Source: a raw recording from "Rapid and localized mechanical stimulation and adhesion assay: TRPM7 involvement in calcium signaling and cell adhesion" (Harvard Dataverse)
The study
The authors vibrate a soft gel beside human umbilical vein endothelial cells (HUVECs) with a glass probe and follow intracellular calcium. One series varies gel coating and hence adhesion; another compares TRPM7 siRNA with non-targeting siRNA.

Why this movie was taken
It is one of many recordings in the coating series, here the low-fibronectin condition (5% of the normal amount, no crosslinker, no siRNA) on 20 kPa polyacrylamide at 37 C. Left: DIC. Right: same field, YPet/ECFP ratio of the Cameleon calcium sensor (higher means more calcium), log scale: blue 1.5 or less, cyan 2.0, green 2.7, yellow 3.7, red 5 or more. Brightness follows sensor fluorescence; colour in dim areas is unreliable. 40x widefield, about 0.4 µm per pixel (inferred). There are 30 unevenly spaced frames over 563 s: 30 s apart up to 120 s, then from 199 s mostly 4-9 s apart, 30 s apart from 266 s, 5-11 s apart between 326 and 353 s, then 30 s again. One stimulus (about 207 Hz) is logged between frames 5 and 6 (120-199 s); neither the vibration nor the probe position is recorded. Fluorescence is smoothed and background-subtracted, without bleach or drift correction.

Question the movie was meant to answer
Does the calcium ratio in a cell on a low-fibronectin gel change after local vibration of the gel and, if so, when, where and for how long?

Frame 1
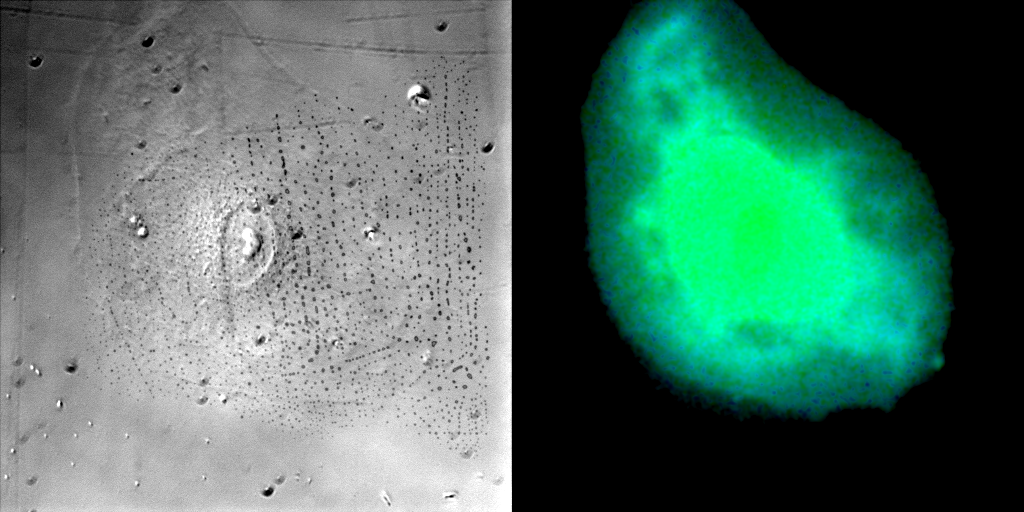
A single human endothelial cell, spread on a soft gel, is sitting near its calcium baseline before any vibration. Endothelial cells line vessels and sense force: integrins bind fibronectin and link it to actin, so gel movement can pull on the membrane and cytoskeleton. In other work, such pulling opens calcium-permeable channels (TRPM7 is this study's candidate), and release from the endoplasmic reticulum can amplify the entry. Pumps in the plasma membrane and reticulum normally hold cytosolic calcium near 100 nM, so even brief entry can register. Cameleon reports the rise because calcium binding brings ECFP and YPet into more efficient energy transfer.

Sparse fibronectin should limit integrin anchorage, and the experiment asks whether force still gets through. Even so, this cell has spread to well over 100 µm, with an oval nucleus, a prominent nucleolus and granular perinuclear cytoplasm in DIC.

The ratio is about 2.4 over the nucleus and thick cell body and nearer 2.1 in the thin margins, with no hot spot or wave front. The shallow gradient may partly reflect cell thickness and weak peripheral signal rather than a true calcium difference. One frame cannot show whether this baseline is steady; the next four unstimulated frames will test that.

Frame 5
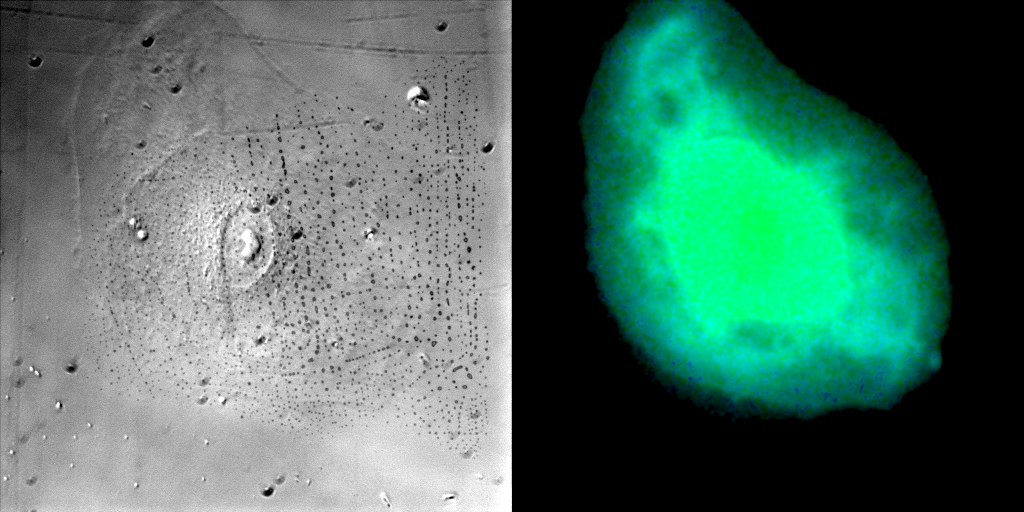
The cell holds its calcium steady through the whole unstimulated period. By the acquisition schedule, this fifth frame falls at about 120 s rather than 78 s, making it the last frame before the logged vibration. The Cameleon ratio stays near 2.4 over the nucleus and cell body and near 2.1 toward the margins, with no spike, wave or progressive drift. Leak into the cytosol and pumping out of it are therefore probably balanced, although a transient that rose and fell within one 30 s gap could have been missed.

The shallow centre-to-edge gradient also persists, so it is a standing feature rather than a fading response. The cell is not inert: its lower margin smooths out slightly, and sensor-poor patches in the upper lobe shift subtly, probably through ordinary edge remodelling and organelle movement. These small changes come without a visible local calcium rise. The cell keeps its spread area, so anchorage on sparse fibronectin is holding, and a later ratio change can be judged against a stable baseline.

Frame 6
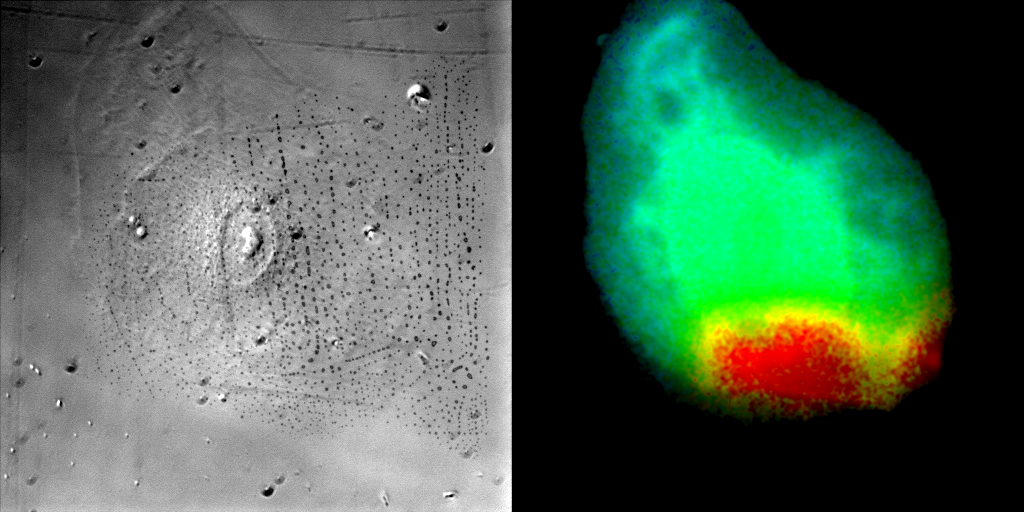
The cell has lost its uniform baseline: calcium is now high along one margin while the rest stays at rest. By the schedule this is about 199 s, the first frame after the logged vibration. The Cameleon ratio has risen from about 2.1 to at least 5 in a zone roughly 60 µm wide beside the lower edge and in a second focus at the lower right corner, joined by cytoplasm near 3.7. It falls to about 2.5 before the nucleus, and the upper lobe is unchanged.

The largely unchanged outline argues against detachment or a large shift in the cell. Channels in this margin probably admitted calcium, perhaps with local reticulum release. Pumps and buffers could confine it, or this may be a young wave caught before it spreads; the 79 s gap hides its onset. Timing favours a response to vibration despite sparse fibronectin, and the probe may have been nearby, but spontaneous activity or membrane damage remains possible.

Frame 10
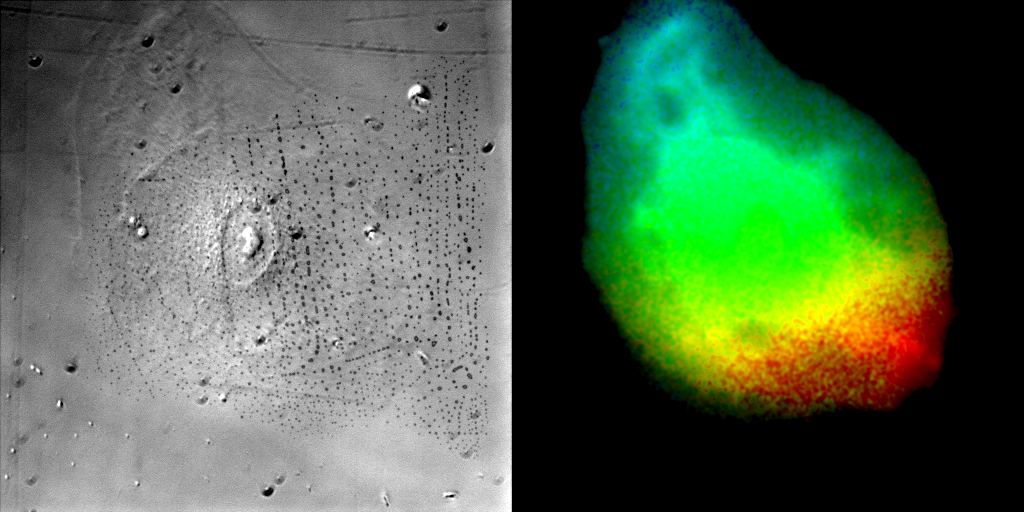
The cell is spreading and then clearing a graded calcium rise that never becomes a full-cell wave. By the schedule, this interval lasts only about 16-36 s after the first post-stimulus frame, not 78 s. The two marginal foci fuse within one frame, and the high zone pushes farthest up the right margin, peaking over the first two frames. Its core then shrinks: the lower-left margin, which rose late, settles at 3-4, while the lower right corner stays at 5 or more.

Calcium over the nucleus climbs only from about 2.4 to 2.7, and the upper lobe stays near 2.1. A self-renewing reticulum wave would be expected to keep its height as it travelled; this one fades with distance, favouring local entry or release followed by buffered diffusion. Pumps are probably winning along the lower edge, while the corner may still be admitting calcium. The unchanged outline shows no gross injury, but a small membrane leak there remains possible.

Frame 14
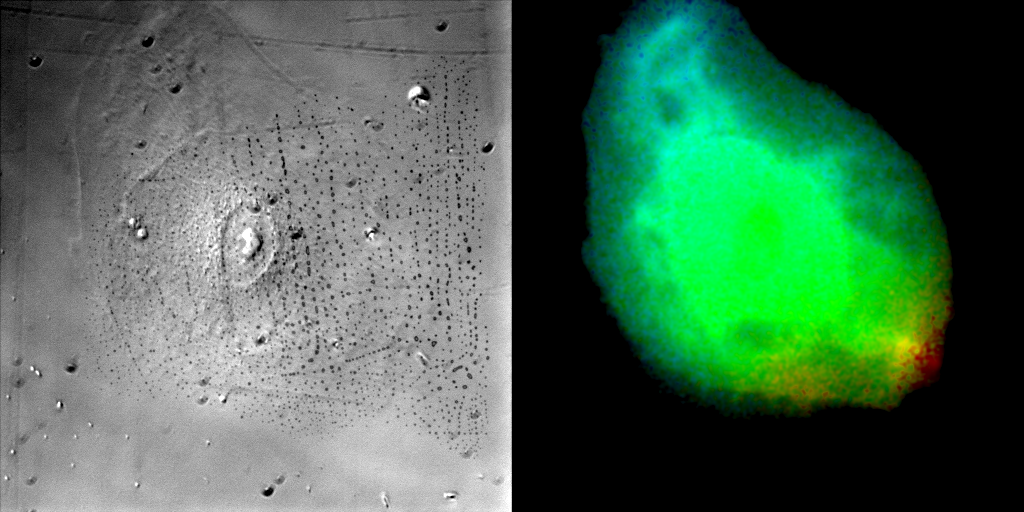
The cell is now recovering: calcium clearance outpaces supply, and the response retreats toward its likely source. Over about 21 s by the schedule (220-241 s), the right flank and lower-left margin fall to about 2.4-2.6, with the largest retreat in the first step. The lower margin lingers near 3.5. Only the lower right corner still reaches about 5, although its dim signal makes the exact value uncertain.

Plasma membrane and reticulum pumps probably drive this clearance, helped by dilution into the cell body. Persistence at the corner suggests entry there is ending more slowly, or thin cytoplasm is clearing slowly. Its steady shrinkage weakens the case for a large, lasting membrane tear, but not for a small resealing leak. The middle of the lower margin, where calcium rose, has drawn in by about 2 µm while the far margins hold, so a weak local contraction is possible.

The nucleus falls with the cytoplasm around it, from about 2.8 to 2.6, and stays only 4-6% above it, close to its excess at rest. This favours a standing sensor or thickness difference over slow drainage; in hippocampal neurons calcium crosses the nuclear envelope without measurable delay (PMC1950097). The upper lobe stays near 2.1-2.2, so no delayed wave has reached it.

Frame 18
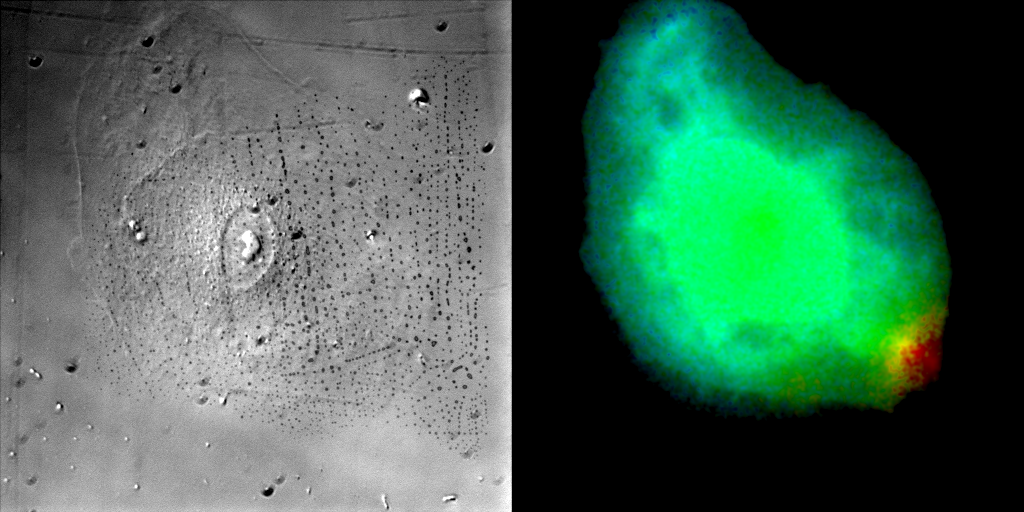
The cell nearly finishes clearing its first response, then raises calcium again at the same lower right corner, with no second stimulus logged. By 266 s on the schedule the lower margin has fallen to about 2.7, fastest in the first step, and the corner has shrunk to a small remnant near 3.5 that has stopped declining. In the final step, 266 to 296 s, the corner regains a compact core at 5 or more, edged by cytoplasm near 3.5. The old focus on the lower margin lifts slightly too, to nearly 2.9. The rebound therefore took 30 s or less, but its true speed is unresolved.

Slow clearance of thin cytoplasm, suggested earlier, cannot account for a new rise; the corner must have renewed calcium entry or release. Candidates are reopened channels, store-operated entry after reticulum depletion, local reticulum release or a reopened membrane leak. The DIC focus shifts slightly, but this would not readily explain so local a rise.

The nucleus stays near 2.6 and the upper lobe near 2.1, so this second rise is still local at this moment.

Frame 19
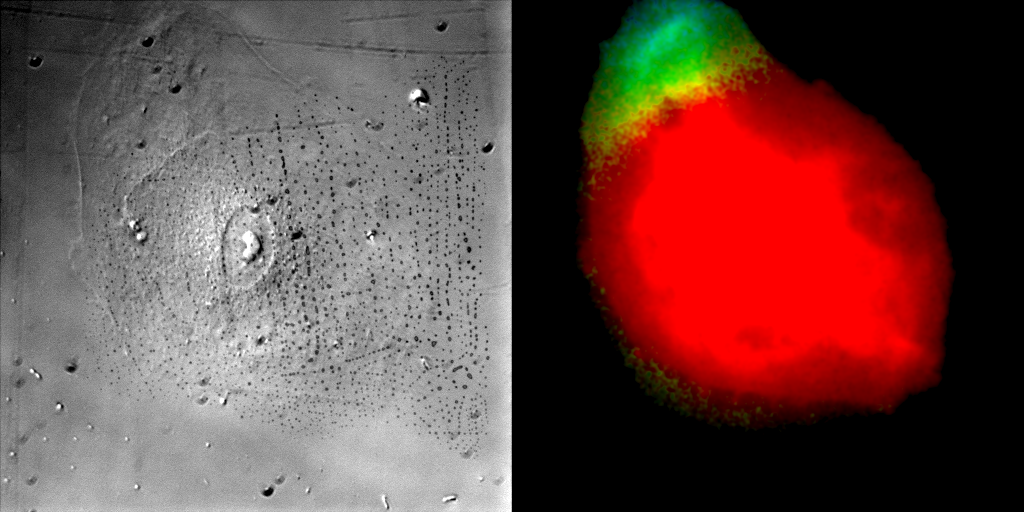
The cell's second calcium rise has escaped the corner and now fills nearly the whole cell. In one 30 s step by the schedule (296 to 326 s), the Cameleon ratio jumps from about 2.1-2.6 to 5 or more across the cell body and over the nucleus. Only the far tip of the upper lobe remains near 2.1-2.7, behind a sloping front, while the dim lower-left edge is patchy and uncertain.

The low tip lies farthest from the active corner, which suggests a wave started there and was caught in flight. Covering roughly 145 µm in at most 30 s requires an average of about 5 µm/s or more, too far and too strong for simple buffered diffusion; regenerative waves in other non-egg cells run at about 15-40 µm/s (PMC4300085). Regenerative reticulum release is therefore likely, probably through IP3 receptors that rising calcium sensitises in neighbouring reticulum. In earlier work on HUVECs on vibrated gels, blocking the reticulum pump or phospholipase C left mostly local responses (PMC3203865), which fits this reading. Massive entry is less likely but possible. The outline and sensor signal persist, arguing against gross rupture. With no second stimulus logged, the link to vibration is indirect.

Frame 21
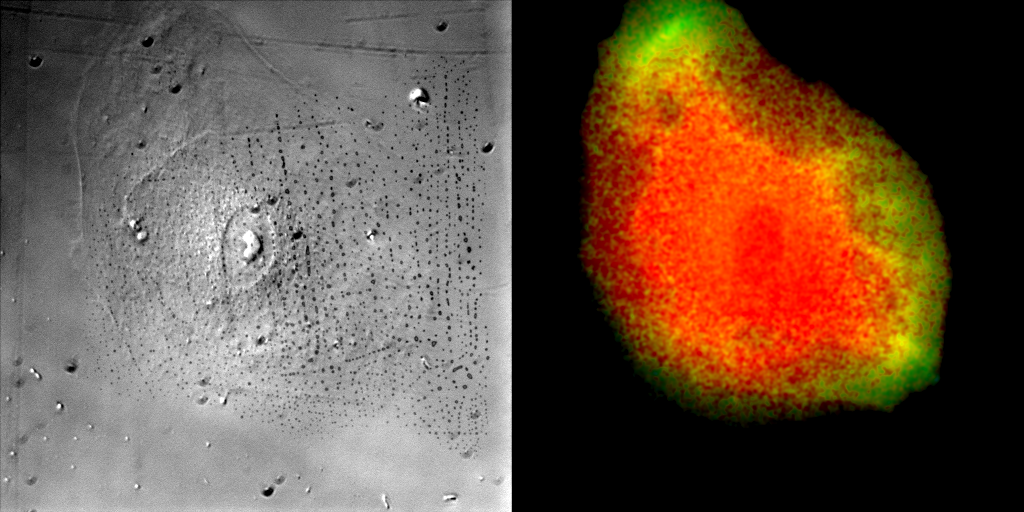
The cell has begun to end its second calcium rise, starting where it began. In the first step, 11 s by the schedule (326-337 s), the lower right corner falls from 5 or more to about 3.4 while the upper tip is still rising. The right and lower margins follow, then the cell body eases to about 4.6 by 342 s, while the left margin stays near 4.8.

Early recovery at the origin fits a travelling wave: reticulum channels probably inactivate there first, and pumps clear thin margins fastest. It also weakens the case for a large, persistent membrane leak at the corner.

In those 11 s the front advances only some 10-20 µm farther, about 1-2 µm/s against the 5 µm/s or more needed to cross the cell. The tip reaches just 2.8-3, so regenerative release probably fails in the lobe, leaving weak diffusion or release. The nuclear region reads about 4.8, roughly 6% above its surroundings, much the same proportion as at rest, so it need not be draining late. The outline changes little over these steps, so recovery starts without new visible retraction.

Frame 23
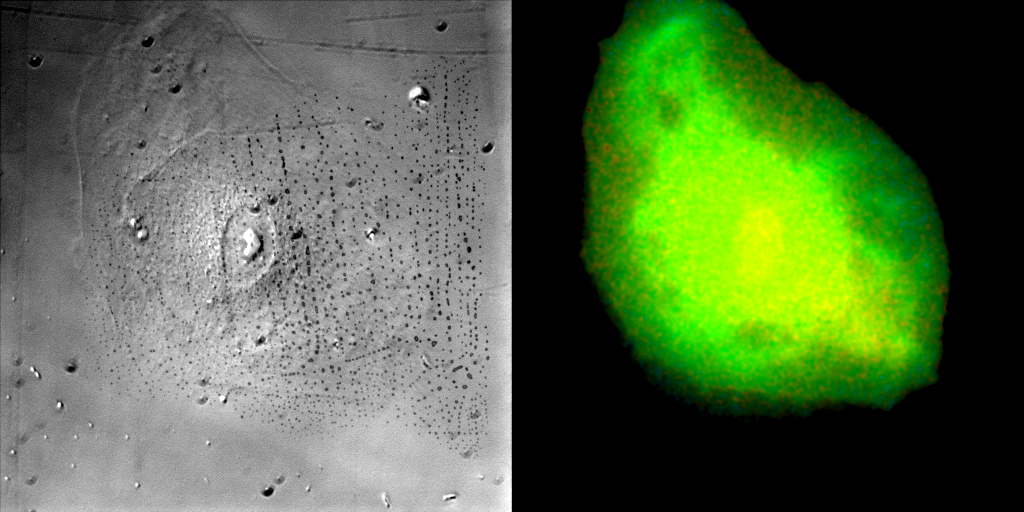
The cell is now clearing its second calcium rise throughout, with removal clearly outpacing release. By the schedule this interval is 11 s (342-353 s). The Cameleon ratio in the cell body drops from about 4.6 through 3.8 to 3.2-3.3, while the right flank is lower, near 2.6-2.8, but not yet at rest. Such rapid, cell-wide recovery suggests that reticulum channels have mostly closed and that reticulum and plasma membrane pumps are working together. The upper tip also falls, so the wave did not restart there.

The nucleus falls in step with the cytoplasm, from about 4.8 to 3.5, keeping an excess of only 5-7%. Nuclear pores therefore cause no resolvable delay, and a sensor or thickness difference probably explains the excess.

The corner's thin edge is already down to about 2.8, but the cytoplasm just inside it stays near 3.3-3.4. That is slightly below the nucleus, yet it is the region farthest above its own resting ratio of about 2.1. Weak entry or release may continue nearby, so a lingering corner source, including a small leak, cannot be excluded.

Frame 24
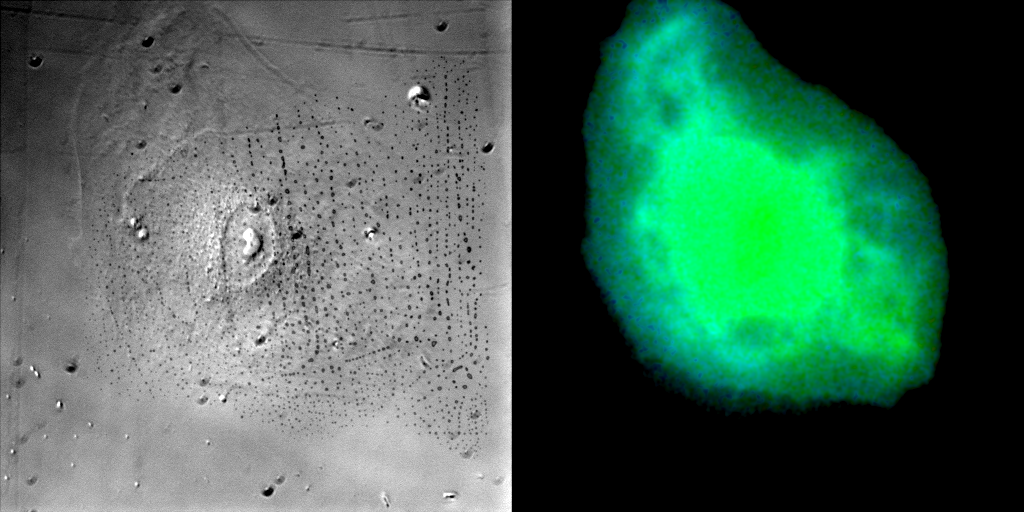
The cell has removed most of the calcium from its second rise and is approaching rest. By the schedule, this is a single 30 s step, to 383 s. The Cameleon ratio falls from about 3.2 to 2.4 in the cell body, to near 2.1-2.3 in the upper lobe and to about 2.2 along the left and lower-left margins. The average fall is slower than the preceding drop, as expected if pump flux declines with calcium, although the ratio is not linear with concentration.

The nucleus eases from about 3.5 to 2.6, with the same 5% excess over its surroundings that it had at rest, so it shows no separate lag.

The lower right region falls to about 2.4-2.5. Yet it stays some 15-20% above its own resting ratio, when most of the cell is within about 5% of rest. Its source is probably weakening rather than fully off, which argues against a large, steady leak. The second pulse grew from a corner remnant, but no third rise is visible. The lower margin and the corner now lie about 4 µm inside their starting positions, a small local retraction on the side that responded first, while the left margin has not moved.

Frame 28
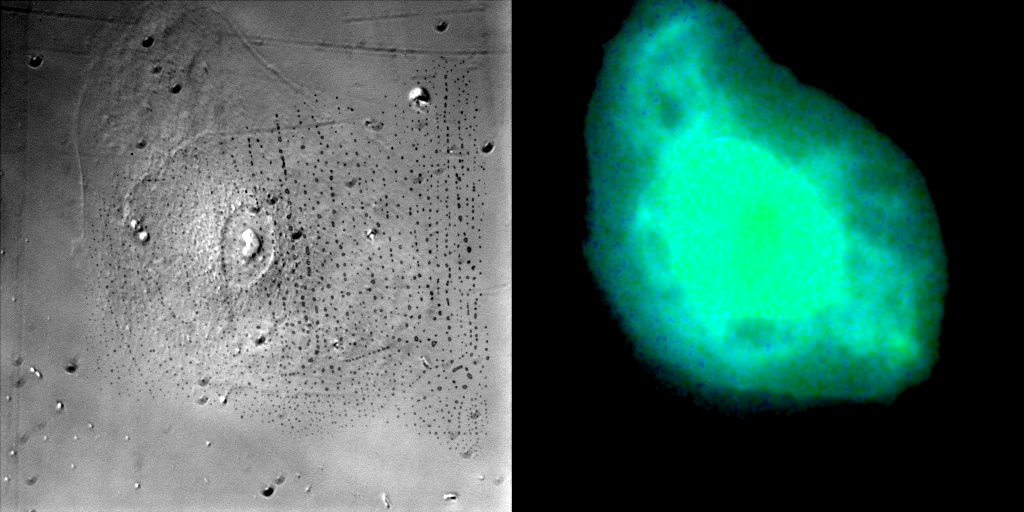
The cell fires a third calcium rise, this time at the far upper lobe, opposite the corner where the second rise first appeared. By the schedule, these four 30 s steps run from 383 to 503 s. A small patch appears at the lobe's tip by 413 s. By 443 s the tip reaches 5 or more, fading to about 2.7 some 25 µm inward and to rest by about 40 µm. By 473 s it is gone, and it stays gone.

The graded, contained shape resembles the first response more than the second, suggesting local entry or release followed by buffered diffusion. The cell body did not join, perhaps because its reticulum was still refractory or partly depleted. The lobe leaves the field, so the true origin may lie outside it. The late timing, with no new stimulus logged, favours spontaneous or secondary activity. Two other recordings of this dataset show similar brief rises confined to one end of a cell, one of them before any vibration.

Meanwhile the cell body declines to about 2.2, slightly below its starting ratio, though bleaching could contribute. The lower right corner falls to about 2.2, still slightly raised relative to the rest of the cell, so its source is probably nearly off.

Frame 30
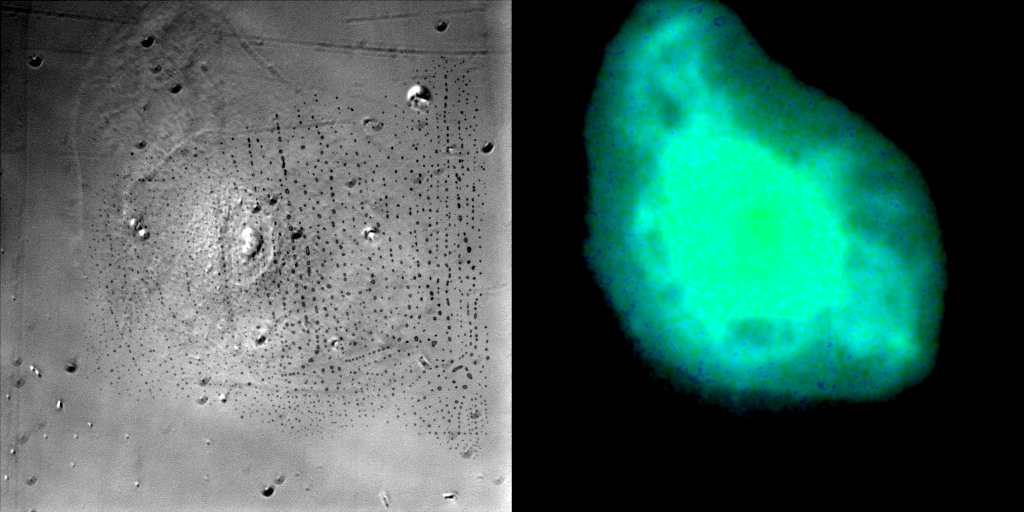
The cell has returned to rest and stays there through the end of the recording, with no fourth rise in these last two 30 s steps. The Cameleon ratio holds near 2.2 across the cell body and 2.1 in the upper lobe, with about 2.3 over the nucleus, so calcium leak and pumping are probably balanced again. These values sit about 5% below the start, which bleaching could explain. The lower right corner fades to about 2.2, close to its surroundings, which suggests that its entry or release has stopped and that any small leak there has resealed. The nuclear excess is 4%, as before vibration, supporting a standing sensor or thickness effect rather than trapped calcium.

The cell remains spread, so it survived these rises without gross retraction. The lower margin and lower right corner have nevertheless drawn in by about 3-5 µm since the start, while the left margin has hardly moved, so a small local contraction or loss of adhesion probably occurred. The altered DIC texture looks like a focus change.

Overall, this one cell on sparse fibronectin showed a local post-stimulus rise, then a nearly cell-wide second pulse and a local third. Only the first is closely tied in time to vibration, and the channel responsible remains unidentified.

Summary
An endothelial cell senses force through integrins, actin and membrane channels, while pumps keep cytosolic calcium low. This cell held a steady Cameleon ratio of 2.1-2.5 for 0-120 s (times here follow the acquisition schedule). At 199 s, the first frame after the logged vibration, calcium was at 5 or more along the lower margin and lower right corner. The rise spread until about 209 s and faded with distance, probably through local entry or release followed by buffered diffusion. It had mostly cleared by 258-266 s, leaving remnants at both original foci.

By 296 s the same corner had risen again, and by 326 s nearly the whole cell reached 5 or more. A front caught in the upper lobe suggests a regenerative reticulum wave, which slowed to 1-2 µm/s there. Recovery began at the corner by 337 s; the cell body was near 3.2 at 353 s and 2.4 at 383 s. The nucleus tracked the cytoplasm around it, with no clear lag. The upper tip rose alone at 413-443 s and had cleared by 473 s. The cell ended near rest at 563 s, still spread, with its responding margin drawn in by 3-5 µm.

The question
The movie answers it partly. Calcium did change after vibration: the baseline is flat at 0-120 s (labels 0-78 s), and the rise at the lower margin and corner is present at 199 s (label 97 s). Onset lies within the unrecorded 120-199 s gap. The lower-left margin and right flank returned close to rest within about 50-65 s of that frame; the original lower-margin focus and the corner never cleared fully before the second rise. The cell-wide rise (326 s; label 349 s) and the upper-tip rise (413-443 s; labels 466-485 s) had no logged stimulus.

Other recordings give a partial comparison. After vibration, a second low-fibronectin cell and a fully coated cell showed strong local rises, another low-fibronectin cell a faint one, and a third low-fibronectin cell and an uncoated-gel cell none. None of these five showed a cell-wide second wave. Brief local rises also occurred without a matching stimulus, once before vibration, so spontaneous activity is a real alternative. With an unknown probe position and no sham control, vibration is the likely trigger of the first rise but is unproven. So few cells cannot show whether low fibronectin weakens the response.

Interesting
1. One corner hosted part of the first rise and the apparent start of the second, over 100 s later. In earlier work, HUVEC cell-wide responses needed both calcium entry and reticulum release (PMC3203865). The corner may hold a lasting entry site or sensitised release channels that eventually triggered the reticulum. Confidence is high that the site recurred, low on mechanism. Test with calcium-free medium, IP3-receptor or store-operated-channel block, and a dye that reports membrane leaks.

2. The second wave weakened at the upper lobe, yet the lobe's tip later fired alone. The lobe may have sparse reticulum or release channels and its own trigger, or the late rise may have entered from outside the field. Similar rises at one end of other cells suggest such local events can be spontaneous. Confidence is moderate for wave failure, low on cause. Test with a reticulum marker, faster imaging of the whole cell and local IP3 uncaging.

3. The cell kept its overall spread shape despite nearly cell-wide high calcium, yet the margin that responded first retracted by 3-5 µm while the left margin held. Local contraction, or weak anchorage giving way after the gel moved, could explain this. Confidence is high for no gross retraction, moderate for the local retraction and low on cause. Test with simultaneous traction microscopy and myosin light-chain phosphorylation on low- and normal-fibronectin gels.

